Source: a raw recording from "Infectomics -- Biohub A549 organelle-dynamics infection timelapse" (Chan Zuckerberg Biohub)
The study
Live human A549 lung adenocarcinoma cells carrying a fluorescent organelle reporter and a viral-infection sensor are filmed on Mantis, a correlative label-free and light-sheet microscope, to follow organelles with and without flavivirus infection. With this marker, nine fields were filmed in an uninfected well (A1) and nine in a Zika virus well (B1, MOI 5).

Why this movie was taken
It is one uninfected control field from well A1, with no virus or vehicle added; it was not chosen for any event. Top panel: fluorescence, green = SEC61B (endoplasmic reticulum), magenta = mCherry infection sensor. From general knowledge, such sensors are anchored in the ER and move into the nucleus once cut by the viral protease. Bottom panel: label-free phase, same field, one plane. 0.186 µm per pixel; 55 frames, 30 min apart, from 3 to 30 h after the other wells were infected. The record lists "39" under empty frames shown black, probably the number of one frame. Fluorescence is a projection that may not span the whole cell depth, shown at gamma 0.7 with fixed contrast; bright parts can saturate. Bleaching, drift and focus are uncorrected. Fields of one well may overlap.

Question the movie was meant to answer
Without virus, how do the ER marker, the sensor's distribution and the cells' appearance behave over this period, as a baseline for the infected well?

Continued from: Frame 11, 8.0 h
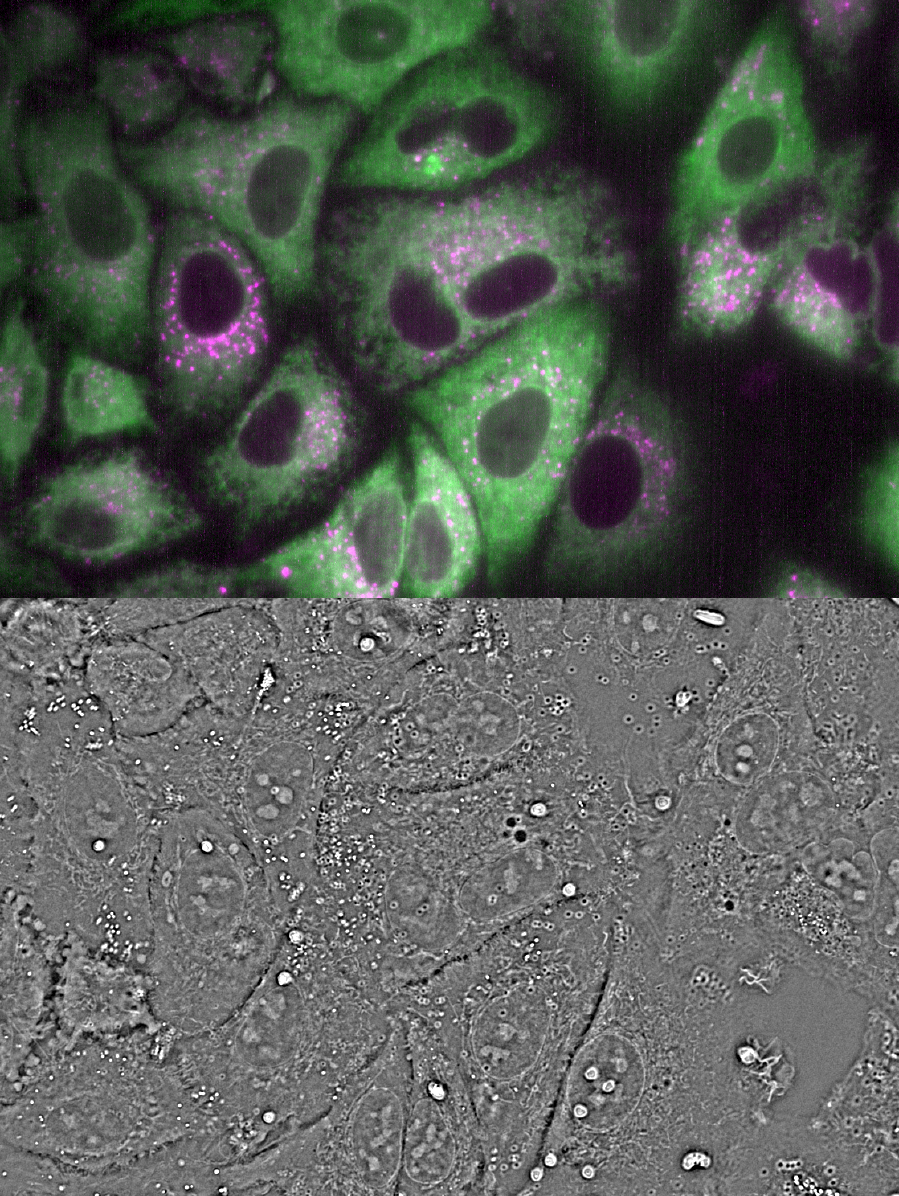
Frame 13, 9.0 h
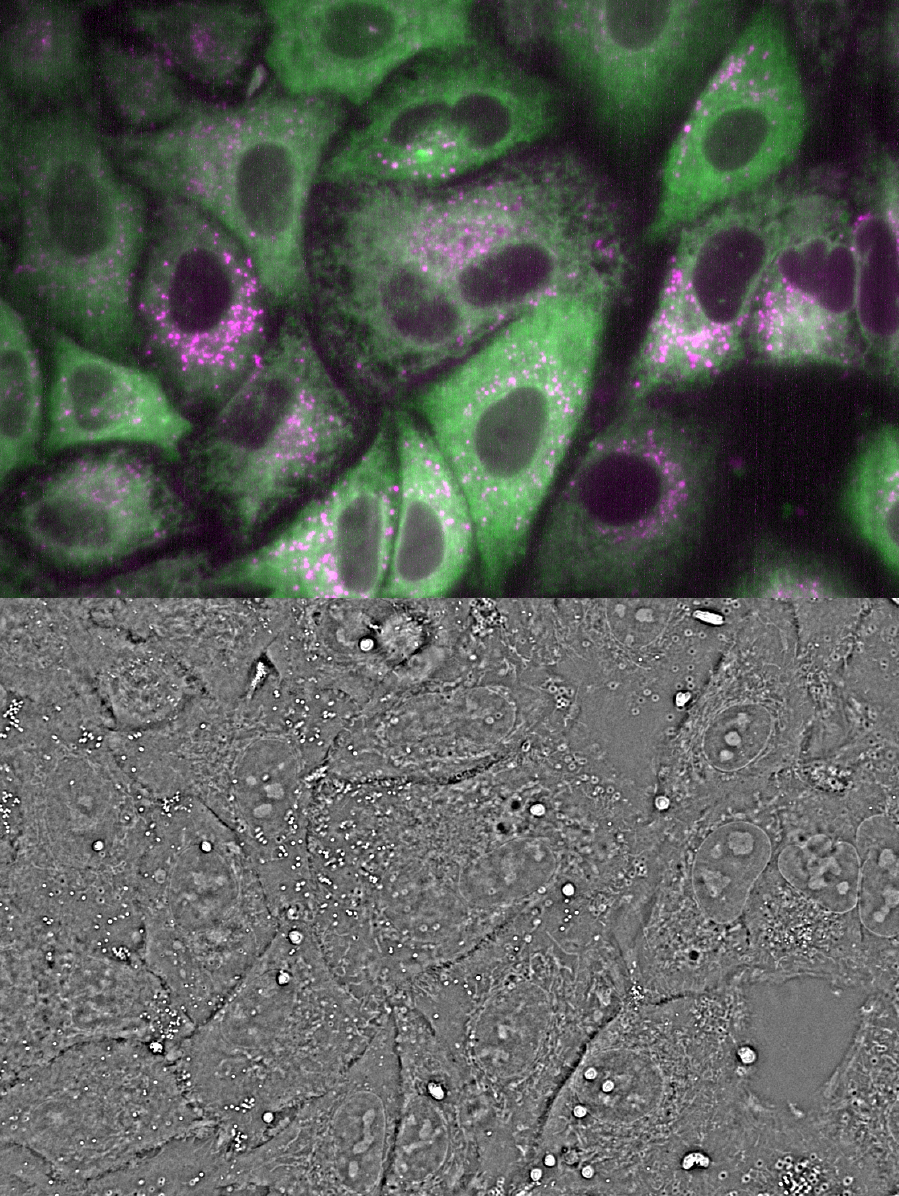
The third division is now confirmed. By 8.5 h a nucleus is visible in the inner daughter, and by 9.0 h both daughters hold pale ovals rimmed by SEC61B, so the nuclear envelope has re-formed. The inner daughter has gone from a compact, ruffled body to a flat cell with a pointed process toward its neighbour, as cortical tension relaxes and new adhesions form. Neither new nucleus is filled with sensor.

Next to the lobed nucleus, the bright neighbour has drawn its lower end back into a narrow tip. The haze over the adjacent nucleus cleared by 8.5 h; the neighbour's overlapping ER probably caused it, though changing focus may contribute. That adjacent cell's mCherry puncta now crowd between its nucleus and the open substrate, as lysosome-like vesicles often do near the centrosome. Haze has meanwhile returned over one nucleus of the binucleate cell as both markers brighten across the field, so it follows imaged depth and is no measure of ER or sensor entering the nucleus.

The nucleus beside the gap has turned from upright to nearly sideways, probably pulled by its cytoskeleton as the cell reshapes. The bare patch has barely changed.

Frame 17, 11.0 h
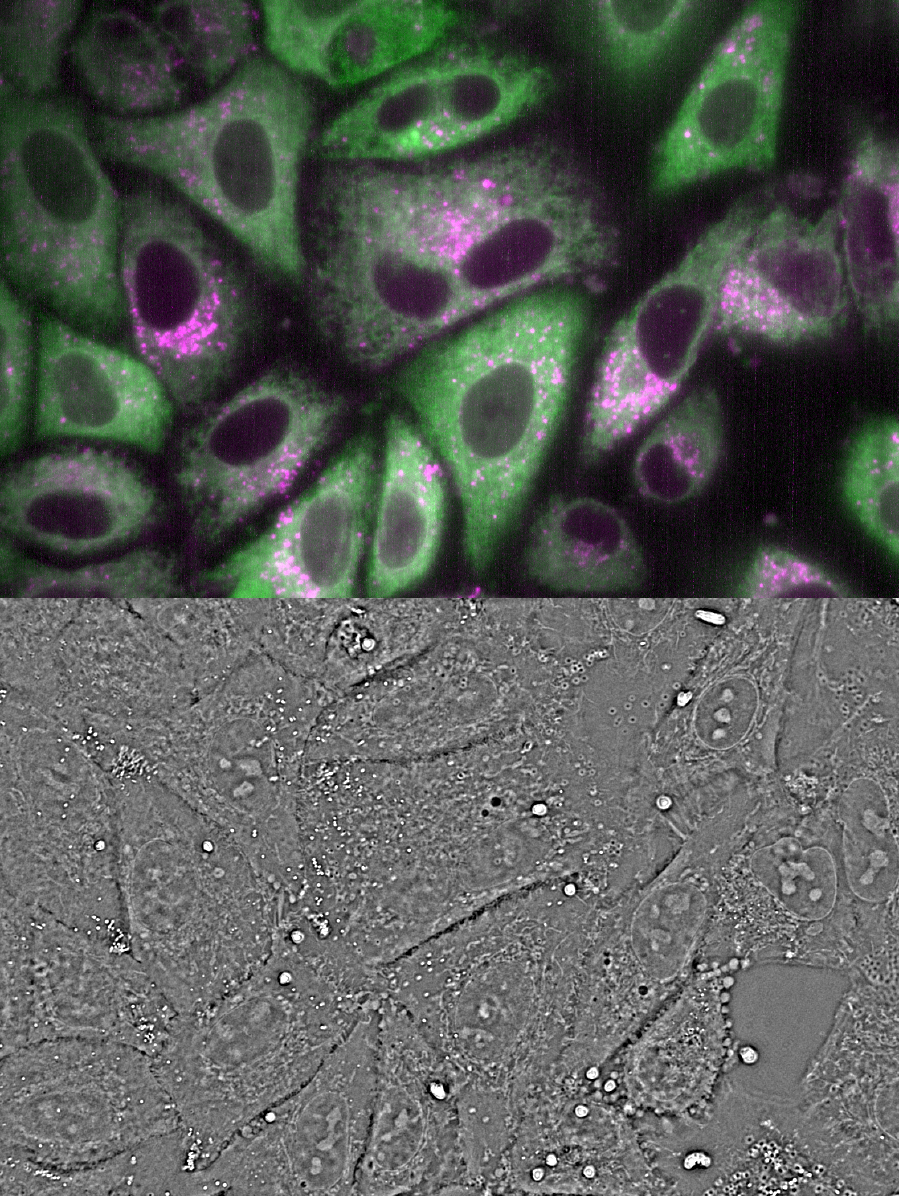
A fourth cell, beside the bare patch, has divided. It was still flat at 9.5 h, with mCherry puncta gathering at one side of a rounded nucleus, perhaps near its centrosomes. By 10.0 h it was compact, fringed by retraction fibres and without its oval nucleus. By 10.5 h it was two lumpy lobes, and by 11.0 h two daughters with SEC61B-rimmed nuclei. Each nucleus is dented where puncta cluster, a common place for the centrosome. Puncta reached both daughters, unlike the lopsided second division, and neither nucleus has filled with sensor.

The mother's retreat probably freed adhesion area: the puncta-rich neighbour has lengthened toward the vacated space, and its nucleus and puncta have moved with it. The lobed nucleus looks smoother in phase, so its folds may be relaxing.

At the upper edge a SEC61B-bright, mCherry-poor cell has come into view beside the bright cell already there. A rough, rounded body stood at this spot in phase at 9.0–9.5 h; by 10.0 h an oval cell lay there, and by 11.0 h it had spread, so a rounded cell probably settled or re-attached. It carries a small round area of mCherry haze that matches a granular phase body. This area does not replace the older cell's nucleus; engulfed material or an unusual nucleus are both possible, and it is not evidence of cleavage.

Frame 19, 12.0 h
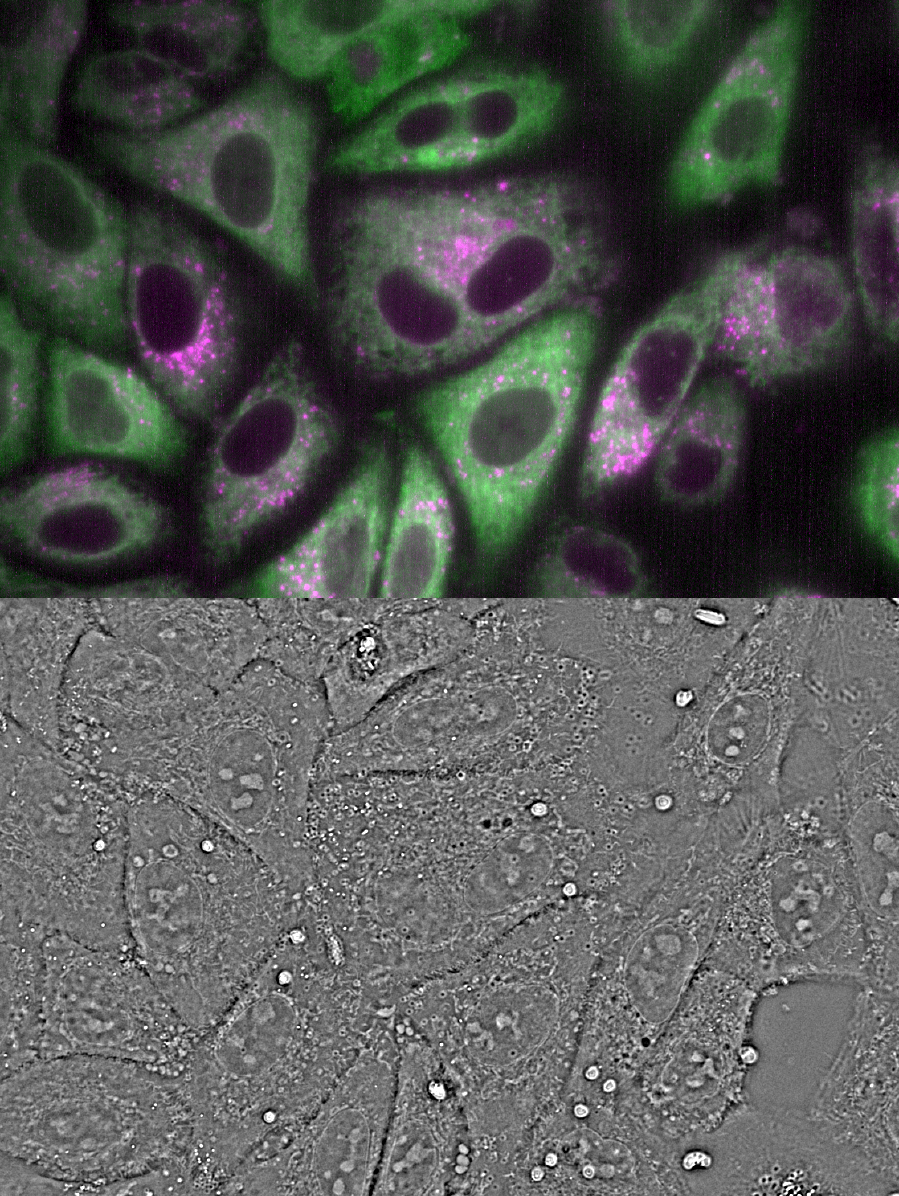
The fourth pair of daughters is finishing its return to interphase. The one beside the bare patch had a beaded, blebbing margin at 11.0 h. By 12.0 h it has a smooth concave edge, a larger and less dented nucleus with distinct nucleoli, and puncta spread from their tight cluster around that nucleus. Its sister, nearer the field edge, has a broader nucleus. Relaxing cortical tension, fresh adhesions and resumed ribosomal RNA synthesis would explain this.

The whole sheet is displaced by about 3 to 4 µm, equally in all its cells, which is stage drift and not collective migration. The bare patch has not shrunk, so no advance into the free space can be claimed for this hour.

In the binucleate cell, haze cleared again within 30 min, exposing a kidney-shaped nucleus, as both markers dimmed across the field; imaged depth changed again. At the upper edge, the small mCherry-hazed area coincides with a granular phase body, and a separate SEC61B-free oval, probably the host's own nucleus, is now visible beside it. An inclusion or engulfed material is therefore likelier than a shrunken nucleus. No nucleus shows clear sensor filling.

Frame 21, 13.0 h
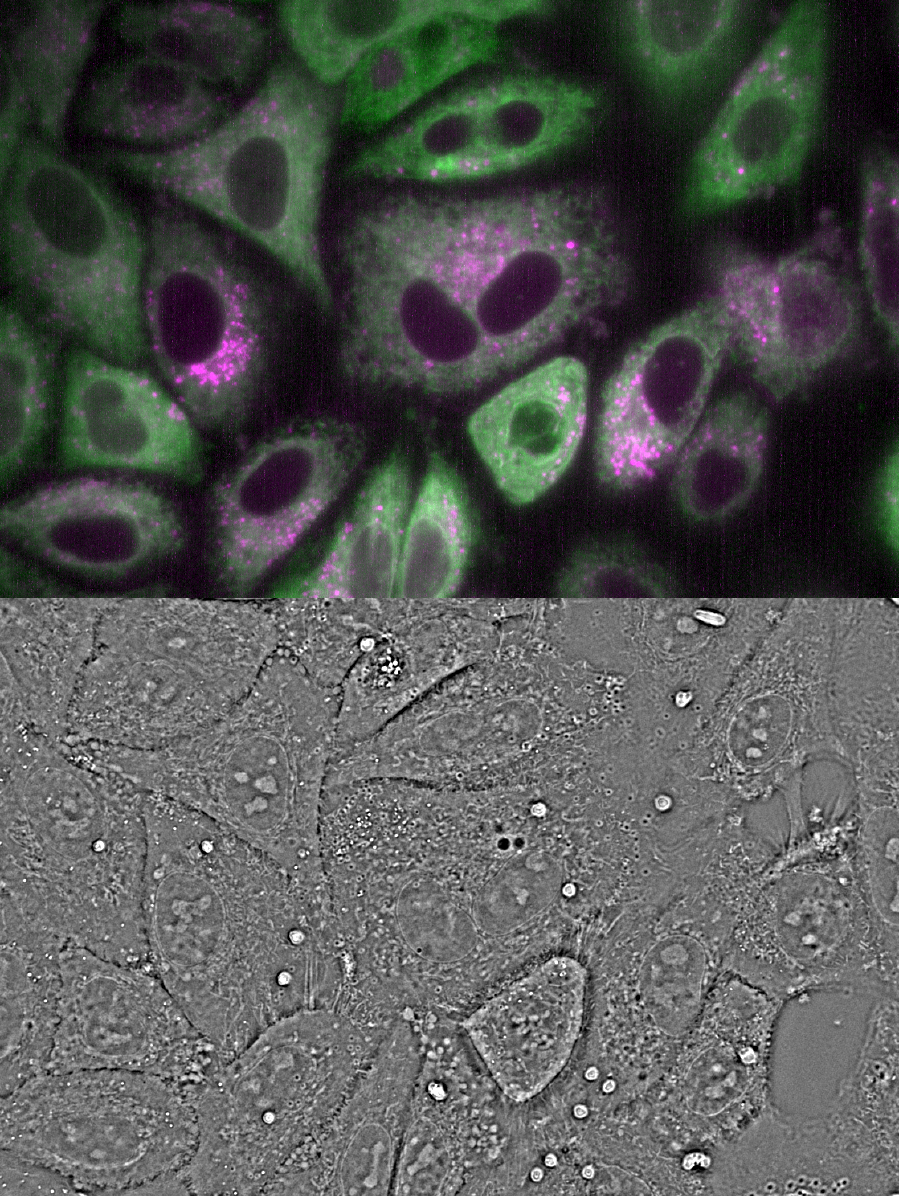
A fifth cell, the bright SEC61B expressor below the binucleate cell, is probably entering mitosis, and within 30 min: it was still flat with a smooth oval nucleus at 12.5 h. By 13.0 h it has pulled away from its neighbours into a compact, angular body with retraction fibres beyond its margin. Its nuclear area is now smaller and irregular, excludes SEC61B more strongly and is indented by ER, with curved ER sheets around it. The faint mCherry haze in that area has roughly halved, as in the cell that entered mitosis at 5.0 h, so its small nuclear pool probably escaped. That fits condensed chromosomes in prometaphase as the envelope opens, as in the third division. Its mCherry puncta are displaced mostly to one side, outside this area.

The sheet shifts as a whole again, which is stage drift. Beside the gap, one cell has withdrawn its upper process and turned its nucleus sideways, which drift cannot produce. Near the open substrate, a lamella has retracted, leaving a fibre-spanned hole, so spreading is not one-way.

At the upper edge, the hazed area and the granular phase cluster keep together inside their host, next to its own nucleus, favouring an inclusion. No nucleus shows clear sensor filling.

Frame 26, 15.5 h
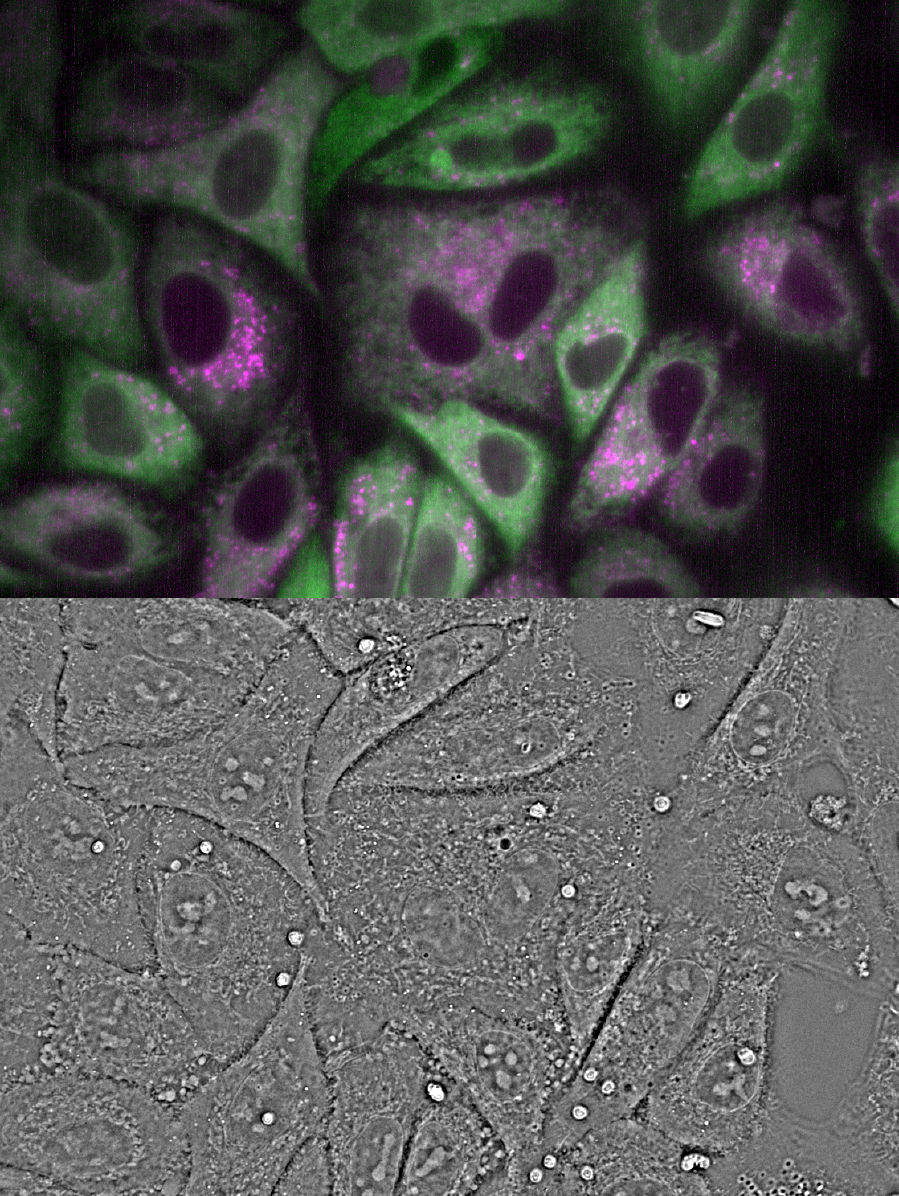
The fifth rounded cell has divided, confirming mitosis. By 13.5 h an actomyosin ring had probably pinched it into two blebbing lobes, and the slit free of SEC61B in one is probably its condensed chromatin. By 14.0 h the daughters were apart and tapered, with small, indented nuclei; by 15.5 h these were larger, smoother ovals rimmed by SEC61B. Shape recovered fast and nuclei slowly, as re-adhesion followed by chromatin decondensation and nuclear import would give. One daughter has wedged between the binucleate cell and its puncta-rich neighbour. Neither nucleus is filled with sensor.

The bright upper cell has lengthened and shows its own oval nucleus beside the hazed body, so that body is most likely an inclusion or engulfed material, not a shrunken nucleus. In the elongated cell below, a dense SEC61B patch persists, probably stacked or aggregated ER; without virus, such a patch alone cannot signal infection.

The fibre-spanned hole has largely closed, but the bare patch remains.

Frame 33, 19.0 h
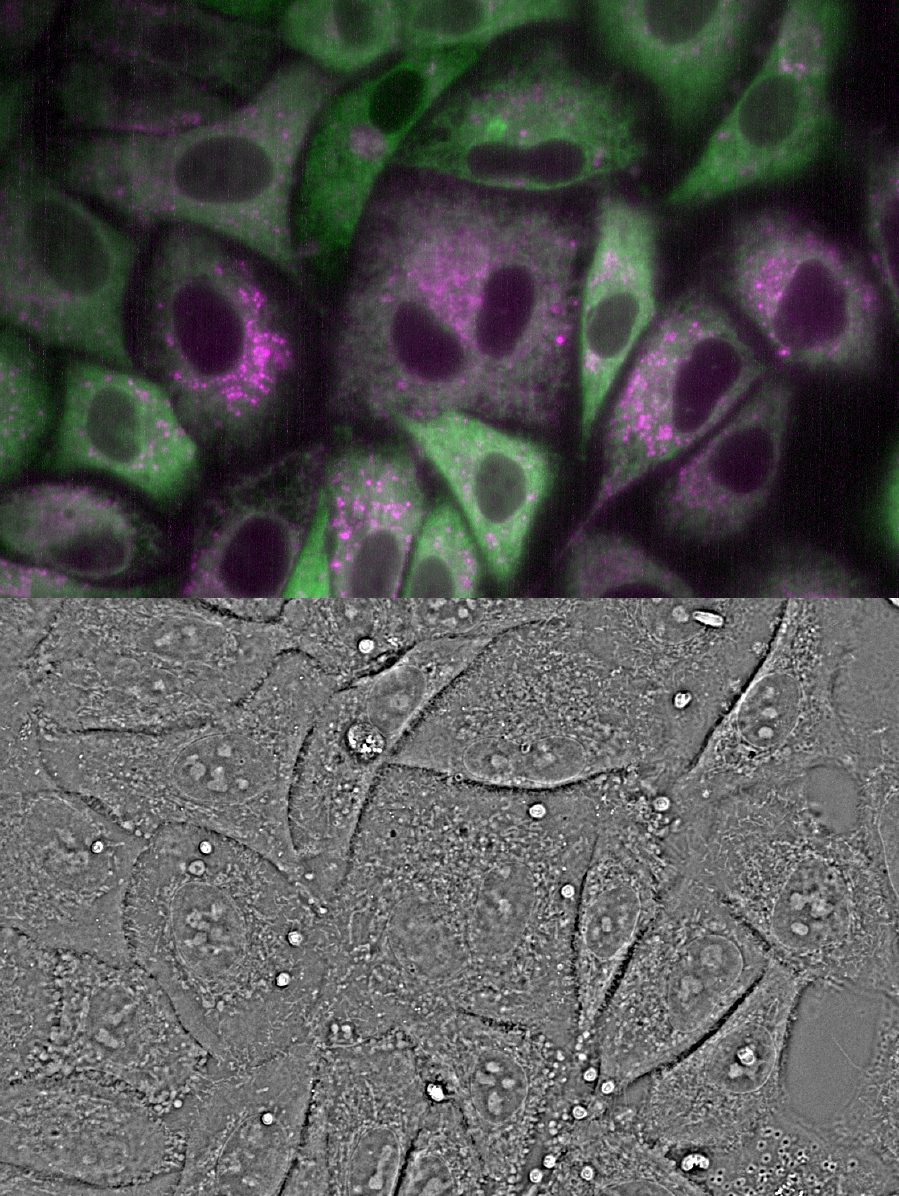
A sixth cell, flat at the upper edge until 16.0 h, has divided. It rounded by 16.5 h, was two SEC61B-bright bodies at 17.0 h, and by 19.0 h is two spread daughters with oval nuclei, neither filled with sensor.

The elongated cell just below has broadened into a fan toward that edge, probably by lamellipodial protrusion, perhaps helped by space freed during the rounding. Its nuclear lobes now form a dumbbell pressed against the smooth concave rear, where contractile actin cables probably push them. They look joined, as in a bilobed nucleus, though two touching nuclei remain possible. The dense SEC61B patch persists.

The inclusion has travelled with its bright host, passing behind the host's nucleus and becoming more compact, as engulfed material being digested might.

The wedged fifth-division daughter has stretched into a spindle as the binucleate cell's edge straightened beside it, and its nuclear dent has smoothed. Its puncta-rich neighbour has dispersed its lower cluster alongside its nucleus and grown a thin tail.

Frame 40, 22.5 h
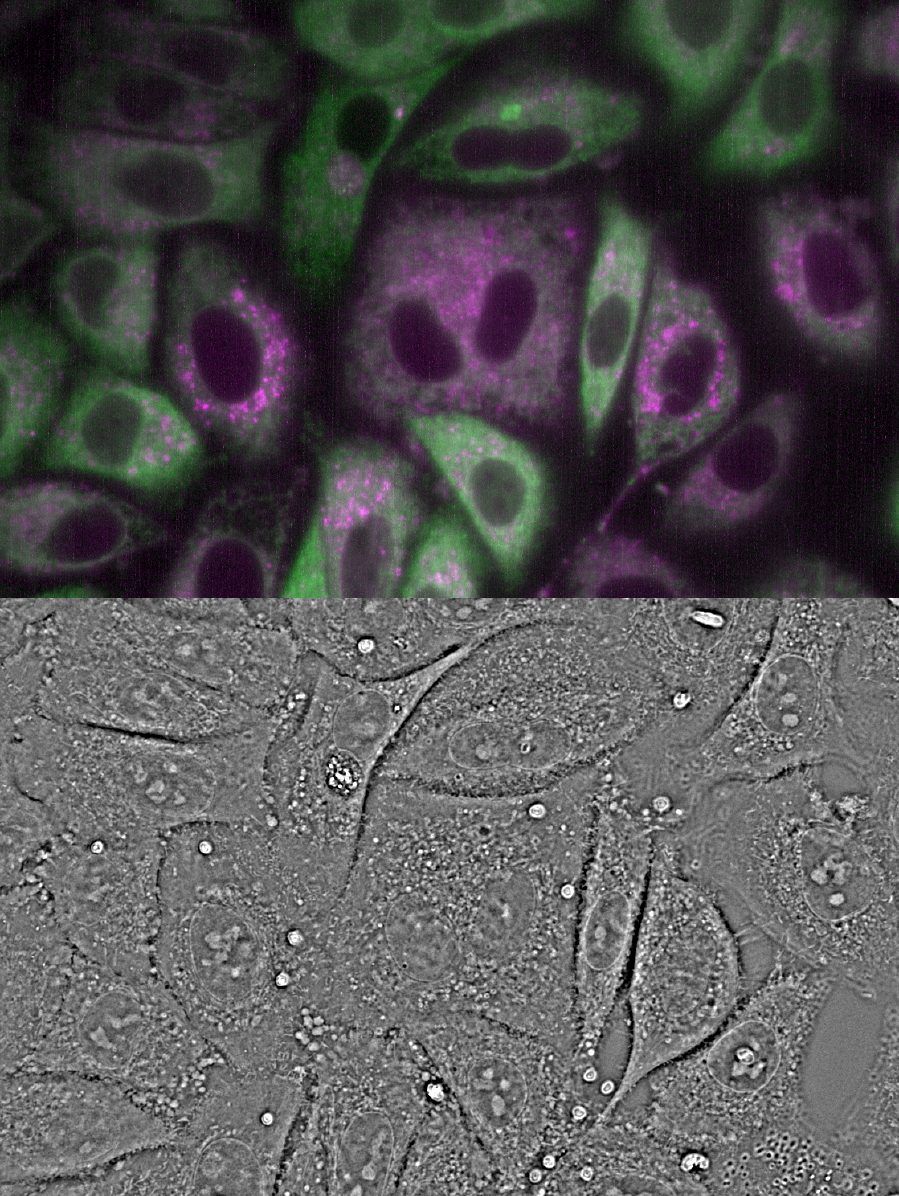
A seventh cell, the dim one at the field edge beside the puncta-rich cell, has divided. It was flat at 20.0 h. By 20.5 h it was a sphere ringed by retraction fibres, crossed by a narrow SEC61B-free slit that suits a metaphase plate. By 21.0 h two small, rough-surfaced bodies stood there, one cut by the field edge, and by 22.5 h the visible daughter had spread, with a SEC61B-rimmed, sensor-poor nucleus.

The puncta-rich neighbour of the spindle-shaped daughter has pulled in, more gradually, to a thick, smooth-edged body with retraction fibres and a thread-like tail holding mCherry. Its nucleus is now indented and its nucleoli are hard to see. Early mitosis would fit, but the persistent tail leaves simple contraction possible.

The fan-shaped cell has narrowed to a lens, so its spreading was reversible. Its nuclear waist has become shallower, and phase outlines a single nucleus, supporting a bilobed one. Its dense SEC61B patch remains.

No interphase nucleus clearly fills with sensor.

